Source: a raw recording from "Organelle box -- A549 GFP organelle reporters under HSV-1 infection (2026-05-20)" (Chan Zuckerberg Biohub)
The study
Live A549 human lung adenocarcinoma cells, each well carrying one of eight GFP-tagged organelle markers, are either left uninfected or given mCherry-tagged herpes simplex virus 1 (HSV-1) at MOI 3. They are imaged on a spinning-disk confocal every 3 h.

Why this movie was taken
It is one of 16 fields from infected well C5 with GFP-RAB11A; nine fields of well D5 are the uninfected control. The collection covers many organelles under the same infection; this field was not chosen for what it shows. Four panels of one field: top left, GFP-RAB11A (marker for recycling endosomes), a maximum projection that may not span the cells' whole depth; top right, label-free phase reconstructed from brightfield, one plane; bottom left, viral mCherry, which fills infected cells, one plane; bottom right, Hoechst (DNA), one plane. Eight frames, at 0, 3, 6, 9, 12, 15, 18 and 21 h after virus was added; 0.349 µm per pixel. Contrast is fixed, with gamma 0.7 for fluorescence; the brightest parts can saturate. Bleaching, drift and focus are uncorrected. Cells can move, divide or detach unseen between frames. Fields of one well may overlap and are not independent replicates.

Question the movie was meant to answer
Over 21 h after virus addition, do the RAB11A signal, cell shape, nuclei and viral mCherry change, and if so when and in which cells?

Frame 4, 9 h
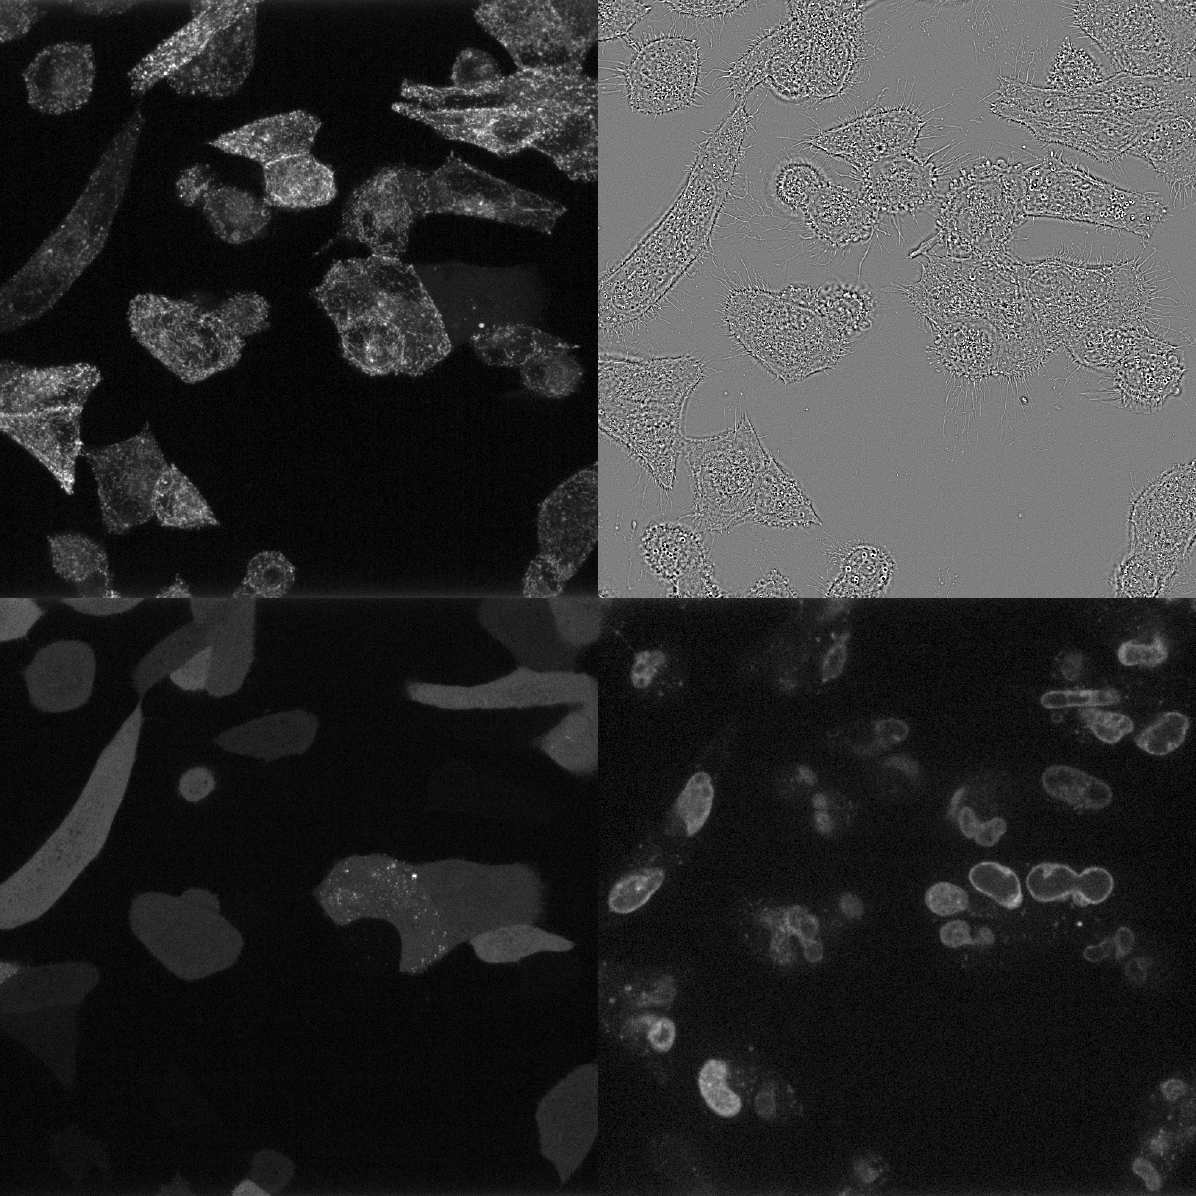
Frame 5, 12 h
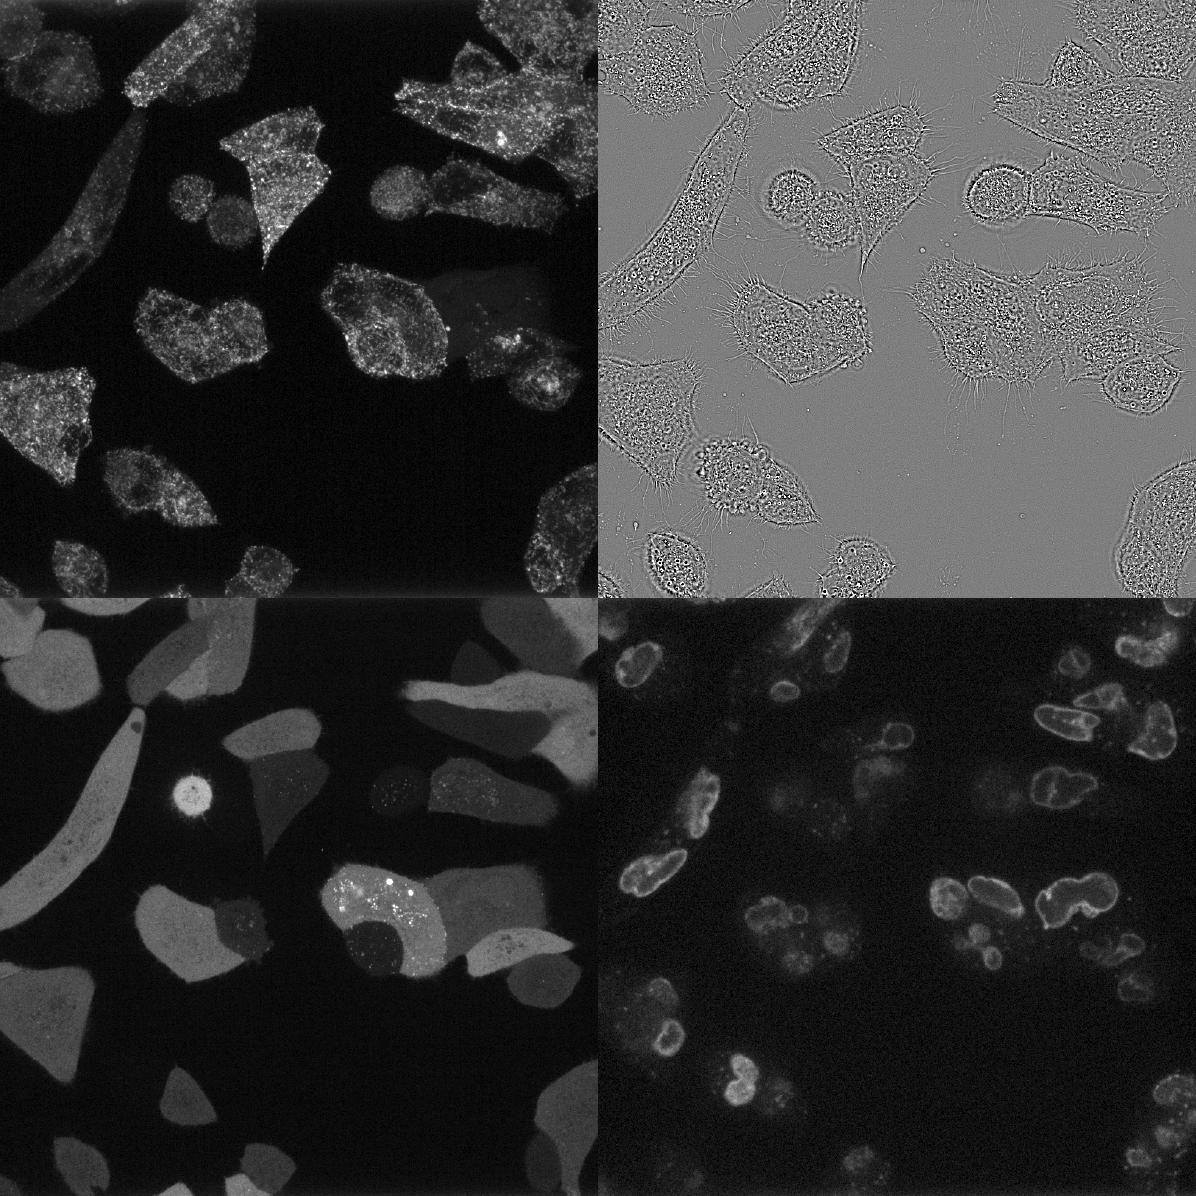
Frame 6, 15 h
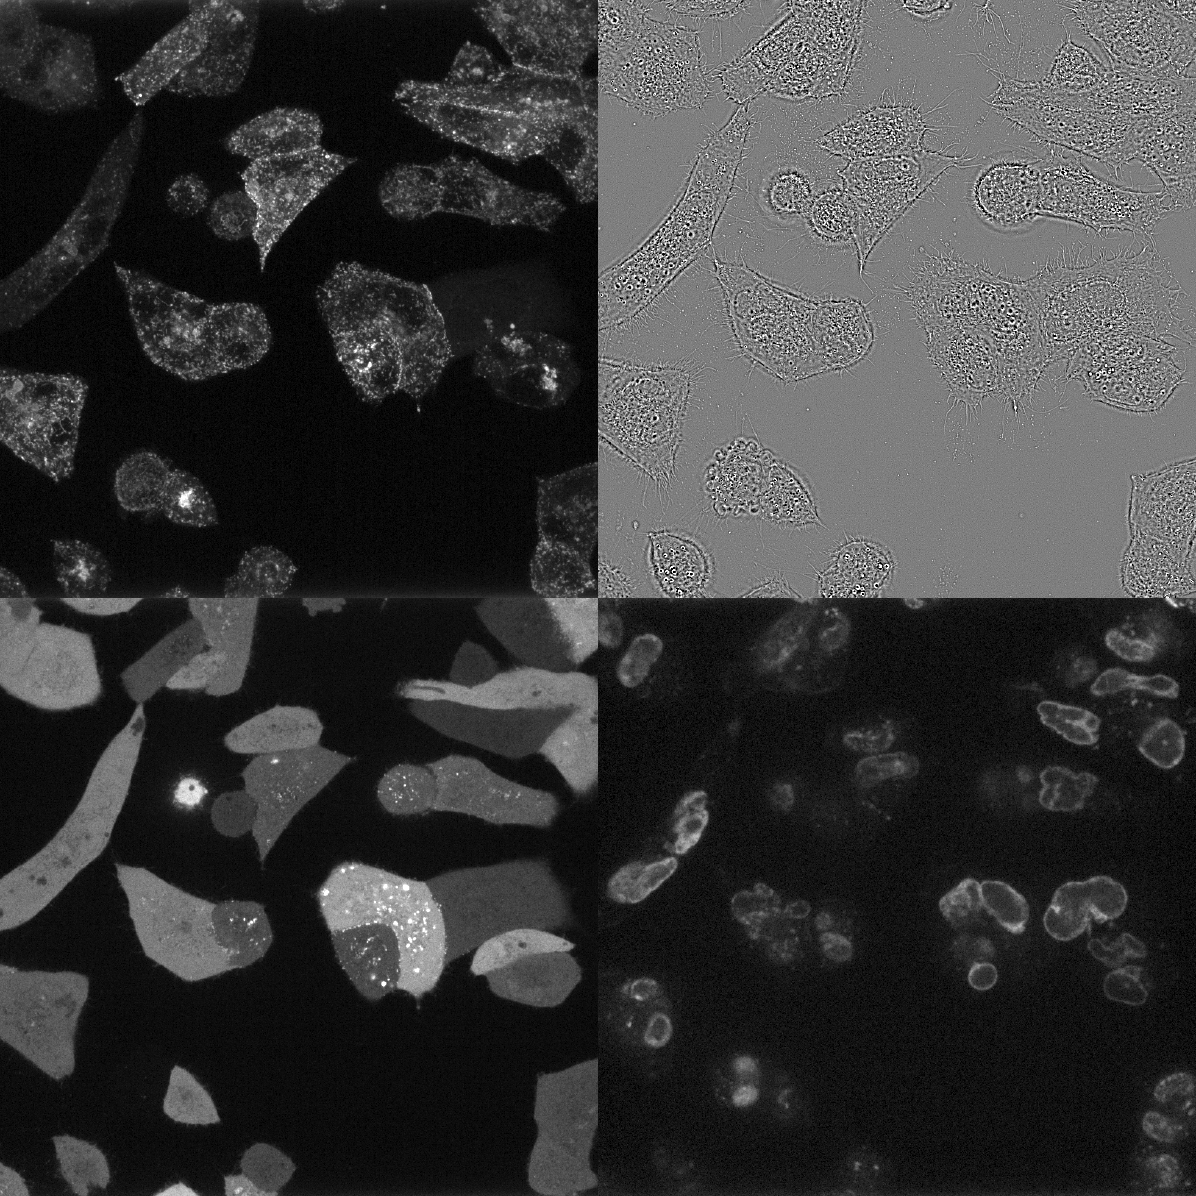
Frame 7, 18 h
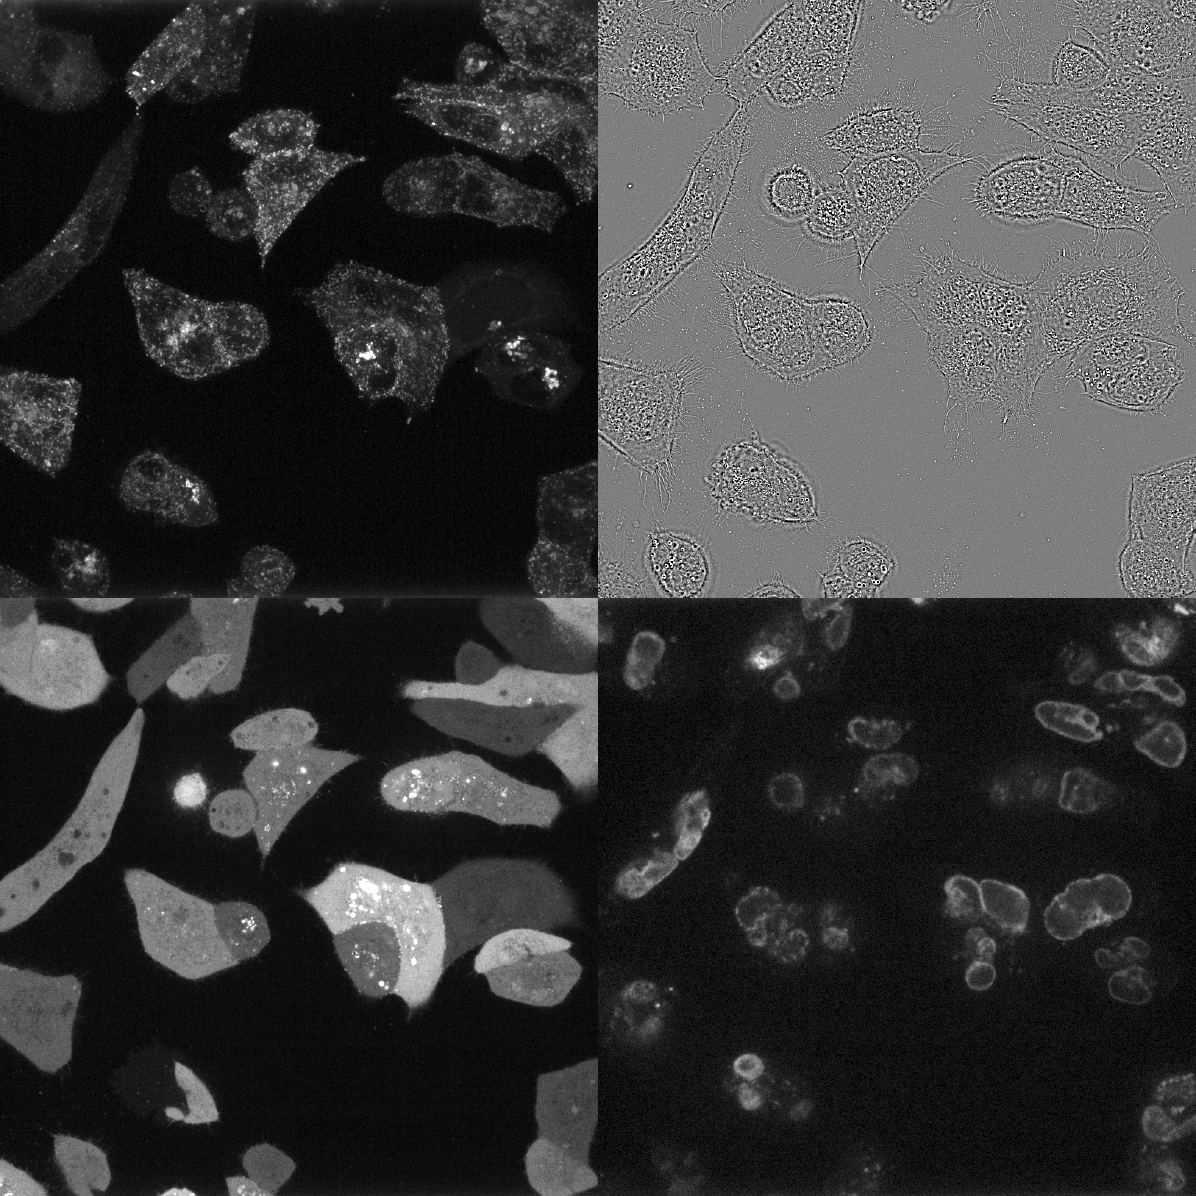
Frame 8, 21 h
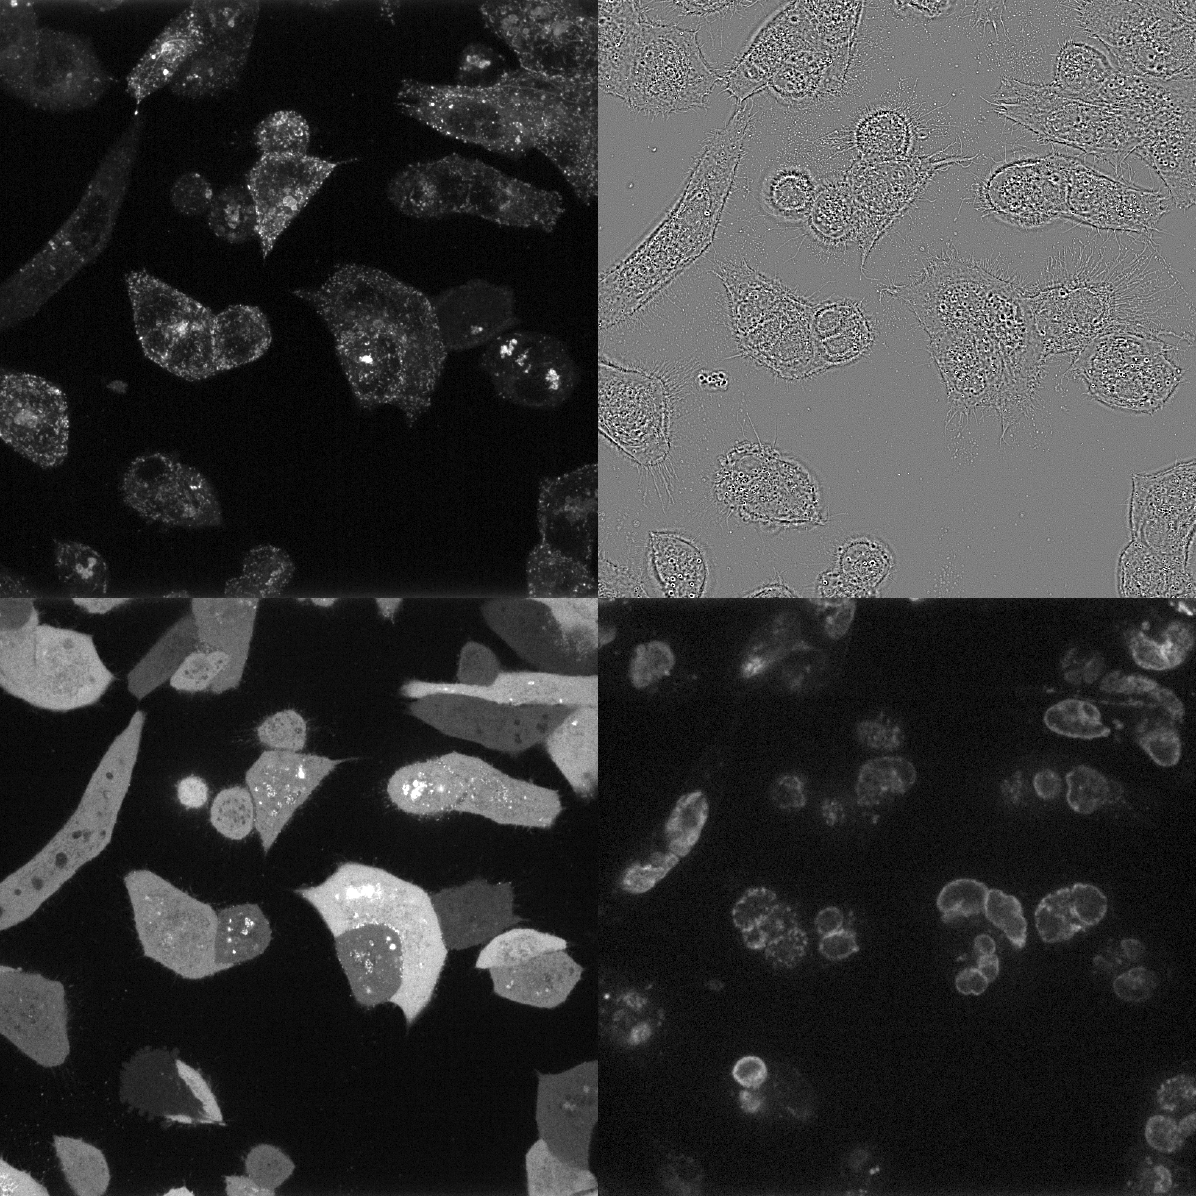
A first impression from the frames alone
Scattered mCherry puncta coarsen into one dense mass over a chromatin-poor nuclear interior. Seen: many small puncta at 9 h become fewer, larger bodies at 15-18 h and one dense mass at 21 h, within the outline of one nucleus whose Hoechst is at the rim. Established: HSV-1 replication compartments grow and coalesce, and poorly tolerated fluorescent capsid tags can give nuclear aggregates. Inference: the sequence resembles fusion or clustering of a viral condensate or aggregate. It could show whether the tagged virus assembles normally. The tag is not identified, and reporter also fills the whole cell.

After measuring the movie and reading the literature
Viral red clump appears over one nucleus
In one cell infected with red-tagged herpes virus, scattered red specks were followed by one large red clump over a DNA-poor part of one of its two nuclei at 18–21 h; whether the specks merged, or the clump is even inside the nucleus, cannot be told, and similar nuclear aggregates of tagged herpes proteins are already known.

Two tests the claim needs cannot be run: depth position of the red mass and faster imaging of merging. The time course also speaks against simple coalescence. In the central cell, bright area over the left nucleus runs 0.5, 16, 5.6, 52, 45 µm² from 9 to 21 h, with a dip at 15 h, while the right nucleus falls from 28.1 µm² at 15 h to 0.6 at 21 h without forming a mass. A paste-in control shows that rising background alone does not hide those bodies. Nuclear rim sharpness does not show a simple focus loss at 15 h.

What is seen is narrower. Faint specks at 9 and 12 h are modestly concentrated over the nuclei (58% of 38 and 78% of 18; p about 0.04, uncorrected), but not later. By 18–21 h one body lies over the left nucleus, with Hoechst lower beneath it at 21 h (50 versus 71.5; placement p = 0.018, not significant earlier). Its size depends on threshold, 25–74 µm² at 21 h, and at the loosest threshold the 18 h body extends beyond the nucleus. mCherry and Hoechst are single planes, so no projection made the overlap, but a single plane cannot separate a nuclear body from one in an indentation. Saturation hides internal structure.

Bodies over nuclei recur in all three other infected fields and are absent from the one uninfected control opened. Growth to one dense persistent body is rare: 2 of 12 flagged bodies, among 143 nuclei. Other cells do the opposite: large bodies give way to small ones, or nuclear clusters fade. Two C_5_13 cells have clusters in or against crescent-shaped nuclei, which strengthens the cytoplasmic rival. Lower Hoechst under bodies is clear in one field (15 of 18) but not in the main field (5 of 12) at 21 h.

I still favour a late nuclear accumulation of a tagged viral structural protein, at about 0.5; a cytoplasmic compartment indenting the nucleus is close behind at 0.35. The tag is not identified, so composition is inference. The first form is ordinary: fluorescent VP26 viruses form nuclear aggregates that increase with time and are not replication compartments (PMC3432071), and VP26-mCherry capsids concentrate where chromatin is sparse (PMC8673650). What is left is one cell whose two nuclei diverge. A z-stack of mCherry and Hoechst, with the identity of the tag, would decide most of it.

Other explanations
1. Cytoplasmic mCherry (lysosomal, autophagic, or a juxtanuclear assembly compartment) indenting or overlapping the nucleus: about 0.35. For: two C_5_13 cells have clusters in or against a crescent-shaped nucleus, one main-field cell has a cluster beside its nuclei; many puncta are plainly cytoplasmic; an indentation would also be Hoechst-poor, and L is arch-shaped in Hoechst at 21 h. Against: early nuclear enrichment; the mass is inside L's outline at the stricter thresholds; no RAB11A on it. No lysosome marker in this movie.
2. Generic mCherry aggregation or cell decline: about 0.1. For: only a subset of cells. Against: nuclear bias at low expression (9 h).
3. The bright mass is a coalescing replication compartment: about 0.05. Published VP26 aggregates are not replication compartments; the mass is smaller than the Hoechst-poor interior.
For the time course separately: nuclear rotation, movement through the plane, or deposition of new material can each replace coalescence; sharpness does not show a simple focus loss at 15 h.

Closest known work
PMC3432071 (opened by passages): fluorescent VP26 HSV-1. Same: nuclei go from single to grainy to aggregates with time; large irregular aggregates, sometimes made of smaller entities; aggregates late in infection with some mRFP tags; cytoplasmic dots too; wild-type assemblons prominent at 16 h; not replication compartments. Differs: known tag, mainly fixed Vero, HeLa and RPE cells; no single nucleus followed through time in the passages read.
PMC8673650 (opened by passages): VP26-mCherry HSV-1 with Hoechst, live spinning disk; capsids concentrate in chromatin-empty regions that grow. Differs: Vero, 4–12 h, 40 s movies; no single mass in passages read.
PMC2913958 (abstract only): mutated VP26 gives nuclear capsid aggregates. PMC6832731, PMC5378911 (abstracts only): chromatin marginalisation. PMC3931630 (abstract only): mCherry is released from a fusion in lysosomes, supporting rival 1.
Left as new: only the long follow-up of one A549 cell, with a mass over one nucleus and not the other.

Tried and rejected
Median-background detection missed the mass and one mask failed at 15 h; not used for sizes. GFP bleed-through rejected. Loss of R's bodies purely by background rejected by the paste-in control. My impression that L was out of focus at 15 h was not supported by rim sharpness and is withdrawn. The pooled Hoechst test was mixed. The placement null had few accepted placements at 12–18 h in several nuclei, so it is weak there. Phase texture over the mass showed nothing clear (SD 54.7 versus 51.9). Projection does not apply to mCherry or Hoechst (one plane each), but a single plane cannot place a body in depth; gamma and saturation exaggerate solidity, though bodies persist after linearising.

